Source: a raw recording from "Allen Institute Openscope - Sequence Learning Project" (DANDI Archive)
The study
Head-fixed mice on a running wheel passively watch three 2 s natural movie clips (A, B, C) while two-photon microscopy images visual cortical areas, before, during and after training on the fixed sequence A-B-C. It asks whether cortical neurons come to predict a learned sequence, and whether several areas do so.

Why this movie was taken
It is one of many recordings, not chosen for its content, from a random-order session with no earlier training on record. Awake female mouse 687158 (126 days, Cux2-CreERT2;Camk2a-tTA;Ai93), primary visual cortex, 170 µm deep, 39 min into the session. GCaMP6f in upper-layer excitatory neurons brightens when a cell fires. Left: fluorescence; right: same field as dF/F against each pixel's clip median (0 to +59%), so steady brightness does not show; flickering speckle is noise. Single plane, motion-corrected, smoothed; 4 raw frames averaged per frame, about 0.42 s apart, 0-59.32 s; pixel 1.19 µm. Onsets (s): A 12.8, 18.8, 22.8, 26.8, 40.8, 50.8, 52.8, 56.8; B -1.2, 6.8, 16.8, 28.8, 32.8, 42.8, 46.8, 58.8; C 8.8, 14.8, 24.8, 36.8, 38.8, 44.8, 48.8, 54.8; grey 0.8, 2.8, 4.8, 10.8, 20.8, 30.8, 34.8. Running: 12-42 cm/s, but mean 0 from 33 to 42 s.

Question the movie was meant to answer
Which cells, if any, change brightness, when, and is there any relation to clips, grey screen or running?

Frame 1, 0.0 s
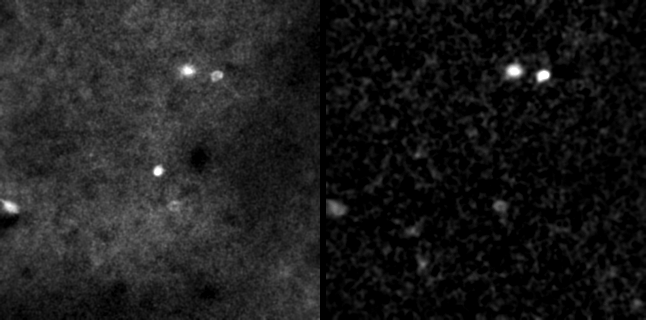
This is upper-layer primary visual cortex in an awake mouse, where excitatory neurons combine input from layer 4, neighbouring cells and feedback from other areas, all scaled by running and arousal. Spikes open calcium channels; calcium binds GCaMP6f, which brightens within tens of milliseconds and dims over several hundred, so each 0.42 s frame reports recent firing, blurred in time. In other work, such cells fire sparsely and selectively to natural movies. With random order and no recorded training, the clip tests stimulus or running responses, not a learned sequence.

At this moment clip B has been on for 1.2 s and most cells are quiet. Two neighbouring cells are strongly active, well above their own medians in dF/F; the smaller is a ring, as expected when GCaMP fills the cytoplasm but not the nucleus. A ring-shaped soma deeper in the field and a cell at the lateral edge are weakly raised. The compact bright body near the centre is absent from dF/F, so it sits near its usual level: perhaps a neuron with chronically high fluorescence, or not a healthy cell at all. The diffuse glow is probably neuropil, and the dark round gaps probably blood vessels. One frame cannot tie the active pair to clip B, since their firing may have begun earlier.

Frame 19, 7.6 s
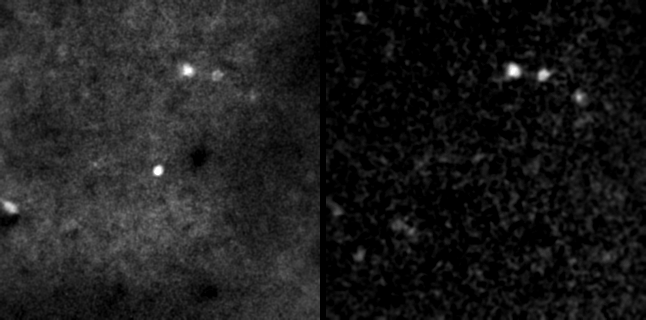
The neurons are firing in brief, separate bouts, and one now looks like a candidate for clip B. The smaller ring-shaped cell of the original pair was active 1.2 s into the first B, had already lost most of its signal by 1.6 s, before grey began, stayed quiet through grey, and is bright again 0.8 s into the second B. That fits a visual response to one part of B, with GCaMP6f shedding its calcium once firing stops, but two presentations could coincide by chance. The weakly raised ring-shaped soma deeper in the field did not return.

Grey lowered the diffuse neuropil signal by about 7% within half a second, probably because patterned input stopped. It recovered by about 3.4 s with the screen still grey, and rose about 3% when B returned.

Single cells kept firing on grey. A ring-shaped soma just above the compact body was strong at 2.1 s. The larger neighbour faded by 2.5 s, fired strongly by 3.8 s and stayed raised into B; the edge cell also peaked near 3.8 s, and another cell was active around 5.0–6.3 s. This is probably ongoing or running-related activity, but the mouse ran throughout, so running cannot yet be separated. A further cell beyond the pair is newly raised in B.

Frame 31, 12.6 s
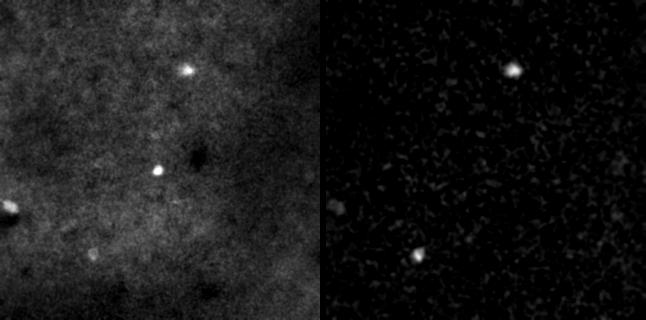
The network is passing activity between small, largely non-overlapping sets of neurons, and the small ring-shaped cell strengthens its case as a B cell. It peaked 1.2 s into this B, the phase at which the first B caught it active, and was still raised at 8.4 s, when a further neuron beyond the pair joined in; both were quiet 0.5 s into C. The ring cell therefore is not responding to just any movie, though two B presentations remain few.

C brought different neurons: a diffuse patch with a bright point at 9.3 s, perhaps an out-of-focus soma or neurites, then three separate cells clear at 10.1 s. One of these, high toward the side, peaked at 10.5 s, when two more upper somata joined. Any of these could follow particular moments of C, but one presentation cannot show it.

Grey again lowered the neuropil signal, by about 5% within a second, but did not silence the cortex. Two nearby cells low in the field had fired strongly by 11.4–11.8 s; the brighter is now dimming as calcium is cleared, and the other is dark. The ring-shaped soma above the compact body was raised at the same time, as it had been in the first grey. The ring cell's larger neighbour has rebrightened before A begins, so its firing again looks ongoing rather than clip-locked.

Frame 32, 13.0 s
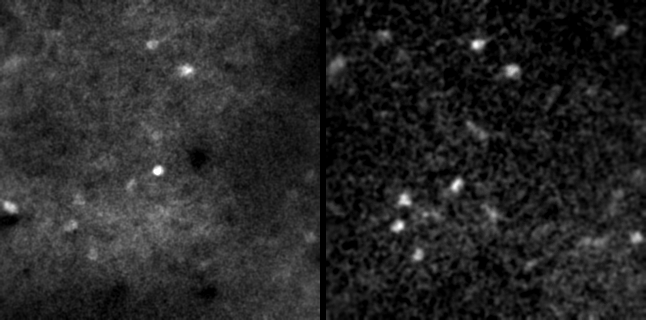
The cortex has switched from a few cells firing on grey to many firing together, and the timing fits a visual response to the onset of A. Clip A began 0.2 s before this frame, long enough for retinal input to reach the upper layers. About ten somata rose from baseline within one frame, scattered over the whole field: several in the lower half, one beside the ring cell's larger neighbour, one at the lateral edge, and fainter cells elsewhere. One of the lower cells had also fired in the preceding grey, so not every cell in the burst is selective for A.

The neuropil signal also rose about 7% across the field, and faint elongated patches, perhaps dendrites, stand out; this probably reflects shared input to many processes. The rise is field-wide and the tissue kept its position and sharpness, so movement is an unlikely cause. A change in running or arousal could still contribute, and one A onset cannot exclude it.

The cell beside the larger neighbour lies on the opposite side of it from the ring cell, so it is a different neuron; the ring cell itself is silent, and its preference for B stands. The larger neighbour, already active on grey, barely changed, while the bright cell from the grey period kept dimming.

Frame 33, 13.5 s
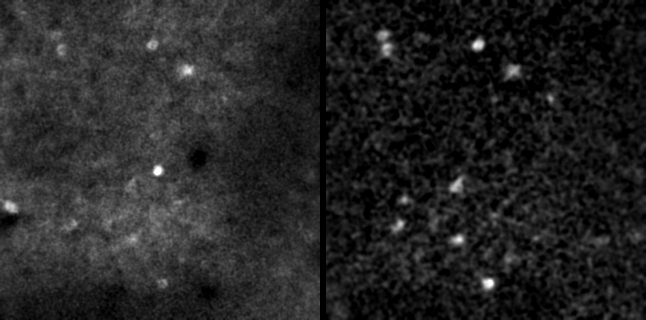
Clip A is 0.7 s old, and the broad burst at its onset is giving way to a partly different set of cells. Two neighbouring cells high in the field (one faint before), one deep cell and one beyond the early central group are newly strong. Several show a dark nucleus, marking them as somata; they may be following later moments of A, though one presentation cannot show that.

The onset cell beside the larger neighbour is still strongly active, so its A response is not a one-frame flicker, while the ring cell remains silent. The larger neighbour is dimming. The other onset cells of the lower half are fading, and the lateral-edge cell and the bright cell from the grey period are near baseline, plausible for a few spikes cleared from GCaMP6f.

The neuropil signal has hardly fallen and remains about 6% above its late-grey level, although the faint elongated patches are gone. The field-wide drive that came with A's onset is therefore outlasting the firing of most of the first cells, as expected if many processes share visual input while individual somata respond only briefly.

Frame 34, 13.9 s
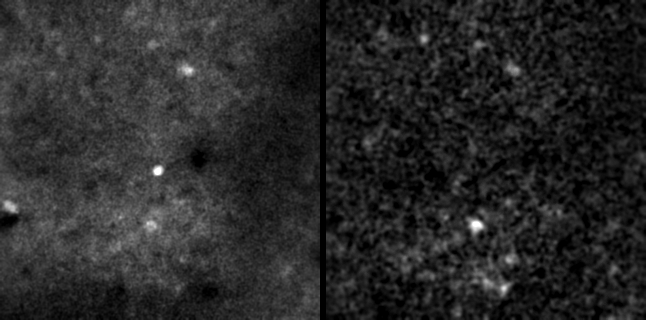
Clip A is still on at 1.1 s, but the active set has turned over again, so these neurons fire in short bouts rather than for the whole clip. One soma in the lower half, near baseline at 13.5 s, is now the strongest cell, with a visible ring. It lies apart from the nearby cell that has just gone dark, while the compact central body has not moved, so a different neuron has fired. A small cell high in the field is also newly raised, and diffuse patches have appeared around the deep cell, perhaps out-of-focus somata or neurites.

The onset cell beside the larger neighbour has dropped sharply and the larger neighbour is still fading. The upper pair, the deep cell and most of the central group have lost most of their signal. GCaMP6f can shed the calcium from a few spikes this fast, so firing probably stopped soon after 13.5 s.

The neuropil signal meanwhile is at its highest so far, about 8% above late grey, and the tissue has kept its position and sharpness. The losses are therefore specific to particular cells, as expected from sparse firing at moments of the clip, rather than a drop in overall drive. Only later A presentations can show whether this order repeats.

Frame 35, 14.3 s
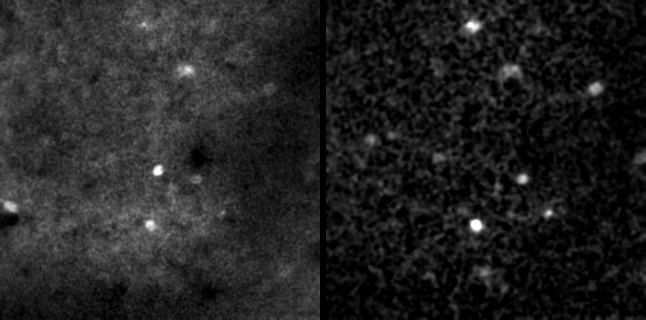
Late in clip A, 1.5 s after its onset, the cortex has recruited another set of neurons while one cell keeps firing. The strongest soma at 13.9 s, in the lower half, is brighter and more compact. GCaMP6f rises within tens of milliseconds, so the increase suggests further spikes rather than a slow rise from one burst.

At least four cells near or only slightly above baseline 0.42 s ago are now clearly raised: one near the upper edge, one toward the side, one beside the central vessel with a faint ring, and a smaller one deeper. They are scattered, so no local patch was recruited together. They may follow later parts of A, but ongoing activity fits equally well.

The small upper cell that was weakly raised has gone dark, and the deep diffuse patches have largely vanished as their cells cleared calcium. The neuropil signal has started to decline but is still about 5% above late grey, so A's field-wide drive has outlasted three successive sets of active somata.

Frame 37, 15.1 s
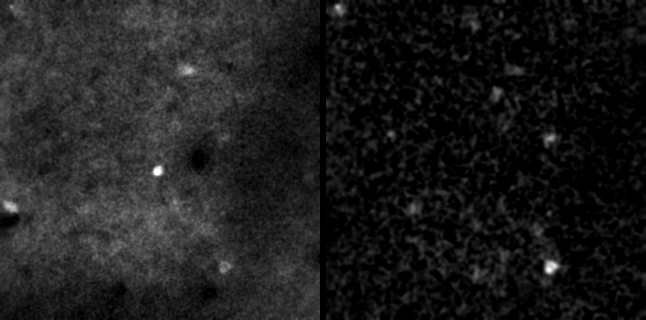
The neurons active late in A had mostly stopped firing before the clip ended, so the arrival of C at 14.8 s did not silence them. The strongest lower soma had already lost most of its signal by 14.7 s, and the upper-edge and lateral cells were fading. The cell beside the central vessel and the smaller deep one lasted until the end of A, and are now near baseline.

C is 0.3 s old, and a deep soma with a dark nucleus has risen from baseline within one frame, along with a weaker cell in the upper corner. The deep soma was also active 0.9 s into the first C, at 9.7 s, and the corner cell was faintly raised 0.5 s into it, so both may be responding to early C. Another cell above the vessel is less likely to be driven by C, because it was already faintly raised before C began.

C's onset has recruited about half as many cells as A's, and the neuropil signal has kept falling instead of rising. A followed grey, whereas C followed a movie directly, so the visual drive may already have adapted to contrast; a stronger effect of A itself would fit too.

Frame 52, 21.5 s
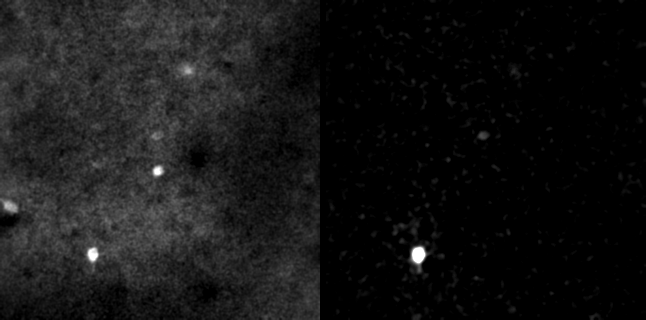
Grey has lowered the neuropil signal by about 4%, yet one soma has fired strongly 0.7 s into it. It is the same lower soma that fired in the previous grey at 11.4–12.6 s. It was at baseline at 20.6 s, late in A, and began to rise at 21.0 s, 0.2 s into grey, so a response to clip offset is plausible. Its size points to a burst of many spikes, and a short process below it, probably a proximal dendrite, is faintly raised too. The ring-shaped soma above the compact body is weakly up, as in both earlier greys.

Clip tuning gained support. The deep soma that rose at C onset was fading 1.2 s in, when a lone upper soma fired strongly; it had fired at the same moment of the first C. In B the ring cell rose at 0.9–1.3 s and the neuron beyond it at 1.7 s, repeating their order in the second B. The ring cell has thus fired in three of three Bs and in no A, C or grey.

The second A was less faithful: the onset cell beside the larger neighbour returned weakly at 0.6 s, but the lower soma that was strongest late in the first A stayed dark at 1.4 s. Two of the first A's responses therefore did not repeat at full strength.

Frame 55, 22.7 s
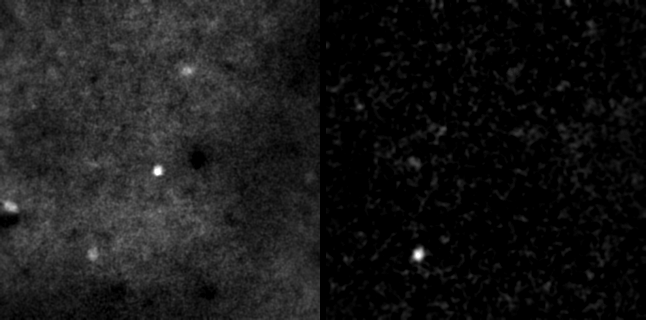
The neuron that fired strongly early in grey has mostly stopped and is clearing its calcium, while the rest of the field stays almost silent. Its soma dims in every frame from 21.5 s with no rebound, and by 22.7 s it is only moderately above its median. A decline lasting over a second is slow for a few spikes in GCaMP6f, so it probably follows a large burst, perhaps with a few trailing spikes. The process below it faded first: thin dendrites usually clear calcium faster, but its weaker signal would also be lost sooner.

The weak ring-shaped cell above the compact body dropped to near baseline within about half a second. One faint patch beside that body may be newly raised, barely above noise. The neuropil signal has climbed back about 4% since grey began, with the screen still grey. It did the same in the first two grey periods, so the drop seems to follow the loss of the clip rather than persist with grey.

The mouse was running throughout, so running alone does not keep these cells active. This quiet field, 0.1 s before A, is a clean baseline for testing whether the onset surge repeats after grey.

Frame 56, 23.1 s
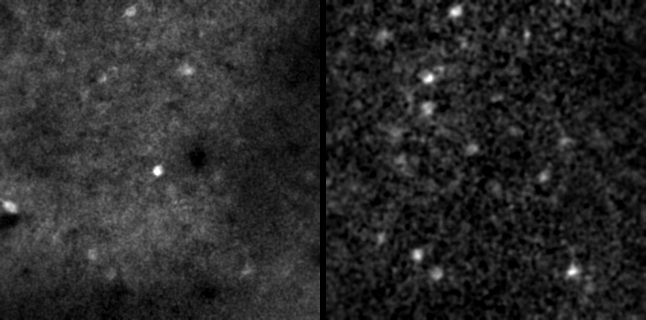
Primary visual cortex has moved from near silence on grey to many neurons firing together, 0.3 s after A began, repeating the timing of the surge at the first A. About eleven scattered somata rose from baseline within one frame: one near the upper edge, two below it, others above the compact body and beyond the central vessel, and several in the lower half. Many also stand out in raw fluorescence. The neuropil signal jumped by about 8% across the whole field, in step with the somata.

The neuron that fired on grey kept dimming, so it did not visibly join in. Only one faint upper cell clearly belongs to both surges; the strongest cells at 13.0 s are not the strongest now. The shared element is therefore the field-wide drive rather than a fixed group of neurons.

The repeat at the same delay, with the tissue steady in position and focus, makes a genuine onset response likely. Both surges followed grey, while the A that followed B recruited few cells, so release from contrast adaptation is a plausible cause. It may not suffice, because B arriving after grey at 6.8 s, with the mouse also running, raised the neuropil by only about 3% and almost no new somata at 0.4 s. C arriving after grey would test it further.

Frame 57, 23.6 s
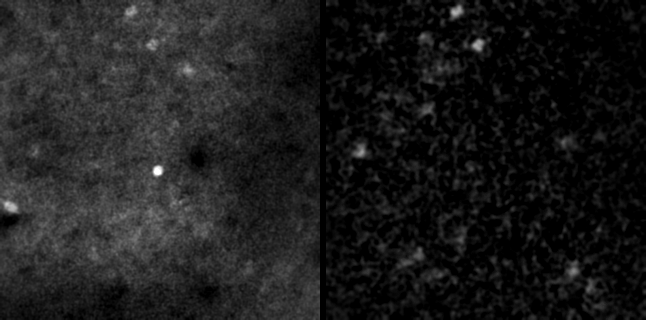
The burst at A's onset is dying away 0.8 s into the clip, and a smaller set of neurons is taking over, as happened 0.7 s into the first A. The somata above the compact body and beyond the central vessel are near baseline, and the lower-half cells are fading. The strongest upper cell has shrunk to a diffuse patch, consistent with a few spikes whose calcium is quickly cleared. The upper-edge cell stays bright, so it probably kept firing.

Two somata have newly risen, one below the upper-edge cell and one toward the side; both also stand out in raw fluorescence. The one below the upper-edge cell is the neuron beside the larger neighbour that fired at 0.2–0.7 s into the first A and weakly at 0.6 s into the second. It has now been active early in three of three As, which makes it the best A candidate so far, though its strength varies.

The neuropil signal has dropped by about 6% in one frame, whereas it stayed high for over a second in the first A. The field-wide response to A's onset therefore repeats in timing but not in duration, and the two surges need not reflect identical drive.

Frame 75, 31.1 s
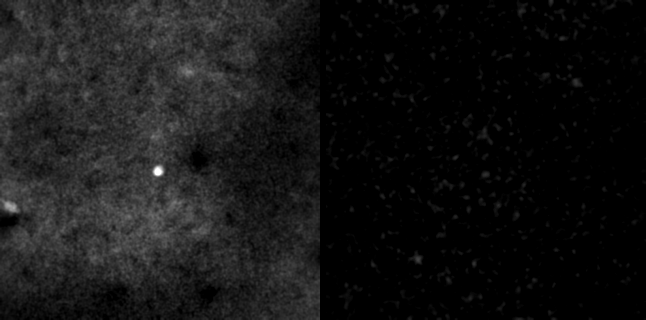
Back-to-back clips recalled several of the same neurons at the same moments, before the field fell almost silent 0.3 s into grey. In C, the upper soma active at 1.2–1.3 s of both earlier Cs rose again at 1.3 s, and the neuron high toward the side peaked at 1.7 s with two other upper somata, as in the first C. In B, the ring cell fired one of its strongest bursts at 1.1 s and the neuron beyond it followed at 1.5 s. The ring cell has now fired in all four Bs and in nothing else. The soma just below the compact body, weakly active at that moment of the 0.0 s B, fired strongly with it, but was already faintly raised late in A.

Both bright B cells were dimming before grey arrived, so grey did not end their bursts. Other work in mouse visual cortex also finds sparse episodes fixed to moments of a movie, with varying gain (PMC8397750).

The A that followed C raised only two somata at 0.5 s, one of them probably a cell of the high pair seen 0.7 s into the first A, and no neuropil surge. A's surge thus depends on what came before. The neuropil signal fell about 5% at the end of B and into grey, the fourth such fall at a change from clip to grey.

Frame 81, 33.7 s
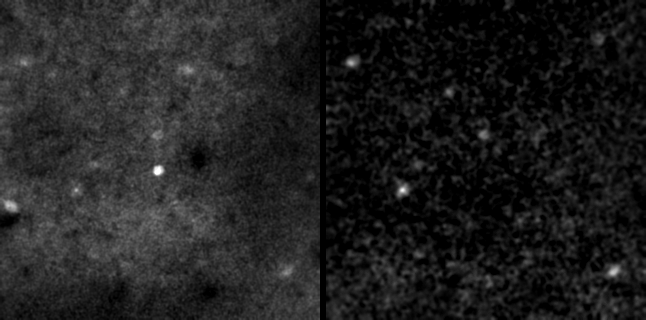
Three scattered neurons fired together during grey, making an offset response a stronger candidate. By 31.6 s, 0.8 s into grey, an upper-edge soma, a ring just above the compact body and a lower soma were all strongly raised; the latter two were perhaps already faintly up at 31.1 s. The lower soma and the ring are the same two cells that were active early in the 10.8 and 20.8 s greys, while the upper-edge soma had not joined before. The lower soma did not fire in the 0.8 s grey, so its response is not obligatory. The upper and lower cells were fading before B and before running stopped, so neither ended their bursts. The ring held its peak until 32.4 s and faded into B.

B brought no broad surge at 0.4 s, and the neuropil rose only about 4%; by 0.9 s three scattered somata were newly clear. The B cell beside the larger neighbour was still near baseline at 0.9 s, when it had already been bright in earlier Bs. Release from contrast adaptation thus looks insufficient for the large surges, which favours a contribution from A. However, running stopped around 33 s, and lower arousal may have reduced the response to B.

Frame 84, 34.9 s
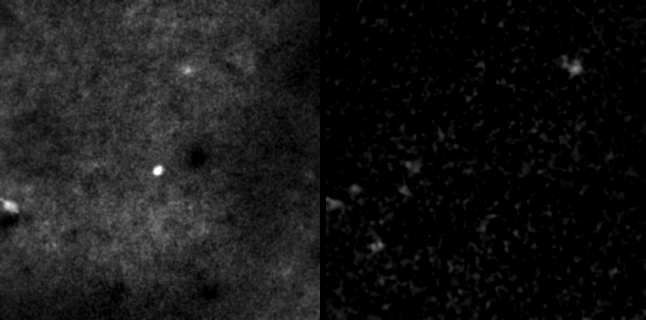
Visual cortex keeps recruiting new neurons through late B although the mouse has stopped, so running is not required for these bursts. At 34.1 s, 1.3 s into B, two somata high in the field rose, along with weaker cells at the edges. One of the two is the ring cell, firing at its usual moment of B but at less than a third of the size of its earlier responses; the neuron that usually follows it stayed silent. A loss of gain without running fits, since locomotion enlarges visual responses of upper-layer excitatory cells in other work (PMC5030095), but one weak trial could be chance. By 34.5 s a ring-shaped soma and a fainter neighbour had joined low in the field. The lateral soma strong at 33.7 s held for about 0.4 s more, then faded, probably because a sustained burst ended before the clip did.

The lowest cell fell close to baseline at 34.1 s and returned at 34.5 s, which may be two bursts.

Now, as grey begins, most cells have dropped and the neuropil signal has fallen about 4%, leaving a diffuse patch where the high pair was. The neuropil had stayed high for over a second after running stopped, and has fallen at every earlier change from clip to grey, so loss of the clip explains this fall better than arousal.

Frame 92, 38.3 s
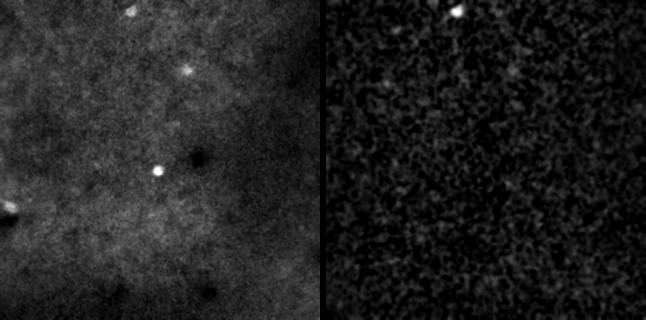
One upper-edge neuron has just fired a strong burst 1.5 s into C, while the mouse is still, so bursts this large do not need running. Its soma went from baseline to the field's strongest signal within 0.42 s, also in raw fluorescence. It is the upper-edge cell that fired at A's onset at 23.1 s, and it was more weakly active 1.7 s into two earlier Cs, so it may follow late C without being specific to it. The upper soma that fires about 1.2 s into C is a different cell and stayed silent this time, as did the neuron high toward the side; both had responded in earlier Cs while the mouse ran.

Before that, the field was almost silent 0.5 s into grey, and the lower soma and ring-shaped soma active in earlier greys did not fire. The larger neighbour rose by 36.2 s and another upper soma by 36.6 s; both preceded C, so they were ongoing or offset activity.

C after grey recruited only two weak cells at 0.2 s, with no broad surge, which adds to the case for a special effect of A, though stillness could also have damped the response.

The neuropil signal has climbed since 35.3 s, about 2% on grey and further during C. Earlier greys showed a similar recovery, so it does not depend on running.

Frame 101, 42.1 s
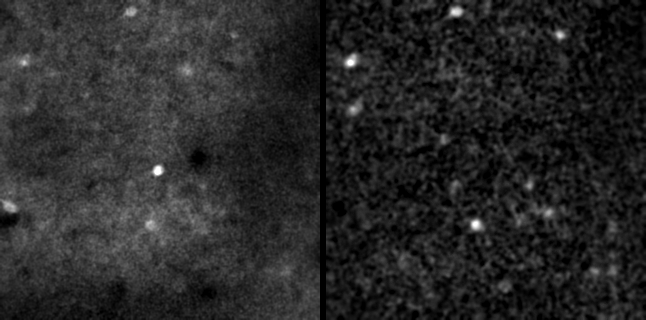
Clip A has now recruited many neurons at 1.3 s, just as running resumes. About eight scattered somata are newly raised, with several weaker ones around the central vessel, and the neuropil signal is up about 4%. This could be a response to late A, rising arousal or a running signal. Late-A drive has some support, because one of the strongest cells is the lower soma that fired at 1.1–1.5 s into the first A. At 0.4 s, A had raised only a few patches, two of them at cells active early in the first A, so A directly after C again brought no broad surge, though the mouse was still.

One lower lateral soma fired strongly 1.9 s into the first of these two Cs, dimmed, and fired again as the second ended, too early for A to have driven it. It was silent late in the three earlier Cs, so it is not a reliable C cell. The somata that did fire late in those Cs stayed silent in both of these, when the mouse was still; weaker visual gain at rest would fit, but two trials in one stop cannot show it.

The upper-edge neuron dropped within 0.42 s, fired 0.7 s into the next C, was quiet at 1.6 s, and is active again during A, so it is not tuned to one moment of C.

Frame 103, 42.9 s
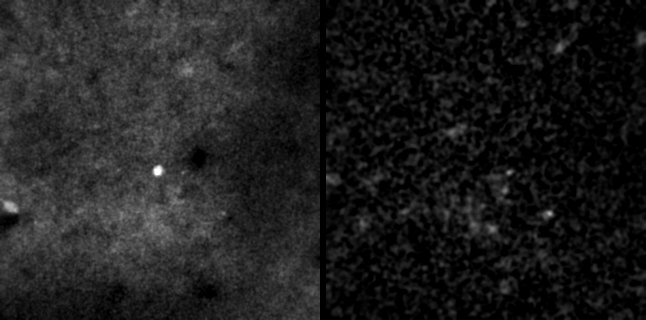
The cells active late in A took turns, then nearly all faded around the clip's end, so resumed running did not sustain this activity. By 42.5 s, 1.7 s into A, the upper-edge neuron and the lateral pair had lost most of their signal, while the soma below the compact body stayed bright. A ring-shaped soma above the central vessel, near baseline 0.42 s earlier, became the strongest cell and also stood out in raw fluorescence, so it probably fired a fresh burst.

Now B is only 0.1 s old, too recent to have silenced them, yet both strong somata are near baseline. In transgenic mouse cortex GCaMP6f can lose half its signal in about 0.14 s (PMC4177405), so one frame is long enough to clear the calcium of a burst that has stopped. The tissue has not moved or lost focus, so calcium clearance is sufficient. A small deep soma remains raised throughout. It was also raised at 1.5–1.9 s into the first A, and so was the soma below the compact body, so part of this late-A activity may follow the clip. Only later frames can reveal a response to B.

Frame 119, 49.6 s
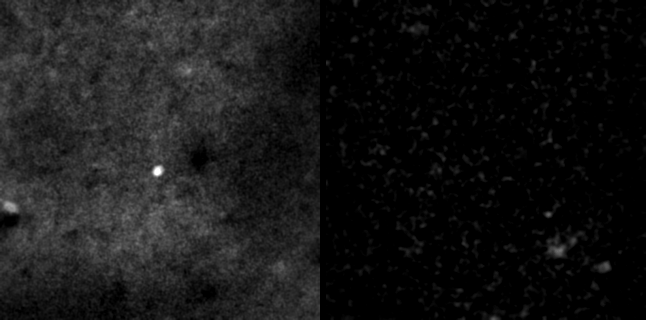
The sparse turnover continues with the mouse running again, and the high soma that dominates both Bs is the original ring cell. It was the field's brightest neuron at 1.0–1.4 s into the first of these Bs and near baseline 0.2 s into C. In the next B it was rising at 0.7 s, peaked about as strongly at 1.2 s, and was still raised at 1.6 s, when two close neighbours joined it, one of them the neuron that usually follows it. It has now fired in all seven Bs whose second second was seen, always peaking 1.0–1.3 s in, and in no A, C or grey. A visual response to that moment of B is by far the likeliest explanation. Its response is back to full size with running, after the weak one while the mouse was still.

Neither C brought a broad surge at onset. In the first, two earlier C cells fired again at about 1.1 and 1.5 s, one deep and one high toward the side. A soma at the lateral edge, strong 0.2 s into that C, had already been so late in B. The second C has a diffuse lower patch and a neighbour raised. The small deep soma active late in A was raised at the end of the second B as well, so it shows no clear clip preference.

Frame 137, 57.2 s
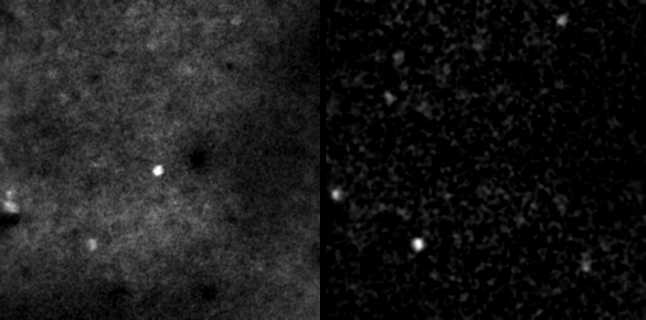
The neurons are still handing firing between small groups, and 0.4 s into the latest A about five scattered somata are newly raised, led by one low in the field. A lateral-edge soma is also bright; it lies at the opposite edge from the one in the first A's surge, so it is a different cell. This A followed C, and the neuropil signal did not rise with it, so it lacks the field-wide surge seen when A followed grey.

C tuning is firmer. The upper soma that fires 1.2–1.3 s into C did so again in both Cs, strongly in the second, and has since cleared its calcium. It has now responded in five of eight Cs and in no other clip. The neuron high toward the side fired at 1.6–1.7 s of both, as in four earlier Cs, though also once in an A. Two other upper somata joined it late in the first.

Repeated A gave mixed evidence. One upper soma was strong at 0.9–1.4 s into one A and 0.6 s into the next, and earlier in the A after C at 27.3 s; another rose at 0.5 s and 0.2–0.6 s of the same As. Neither is clearly active now, so they prefer A without responding reliably.

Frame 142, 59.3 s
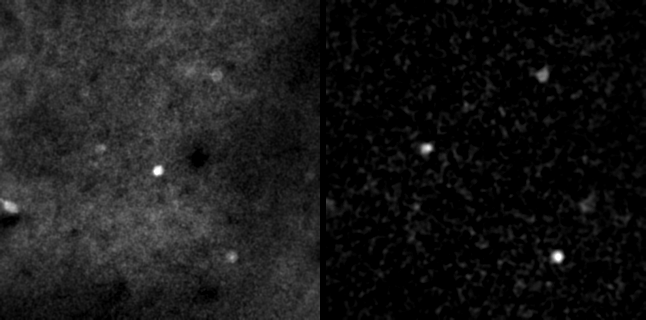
The neurons recruited early in A stopped firing well before the clip ended, and a new small set has risen as B begins. By 0.8 s into A the lateral-edge soma was at baseline and the low one had lost most of its signal; an upper soma held briefly at 0.4–0.8 s. By 1.7 s almost nothing was active, although the mouse was running, so late A does not reliably drive this field, and the broad activity at 42.1 s probably owed something to movement or arousal.

A soma low in the field was already raised about 0.1 s into B, almost too early to be driven by it, and is now the strongest cell. Two others rose from baseline within one frame. One of them, with a visible ring, is the original ring cell, now in its eighth B; at 0.5 s it is only starting its usual rise, and the movie ends before its usual peak.

Over the minute, sparse firing accompanied clips, grey, running and stillness alike, but part of it was locked to the clips. The ring cell fired in every B and nothing else, a few somata returned at fixed moments of C in most presentations, and neuropil fell at each change from clip to grey and rose at each change back. A's large onset surges came only after grey, and no single cell followed A as reliably.

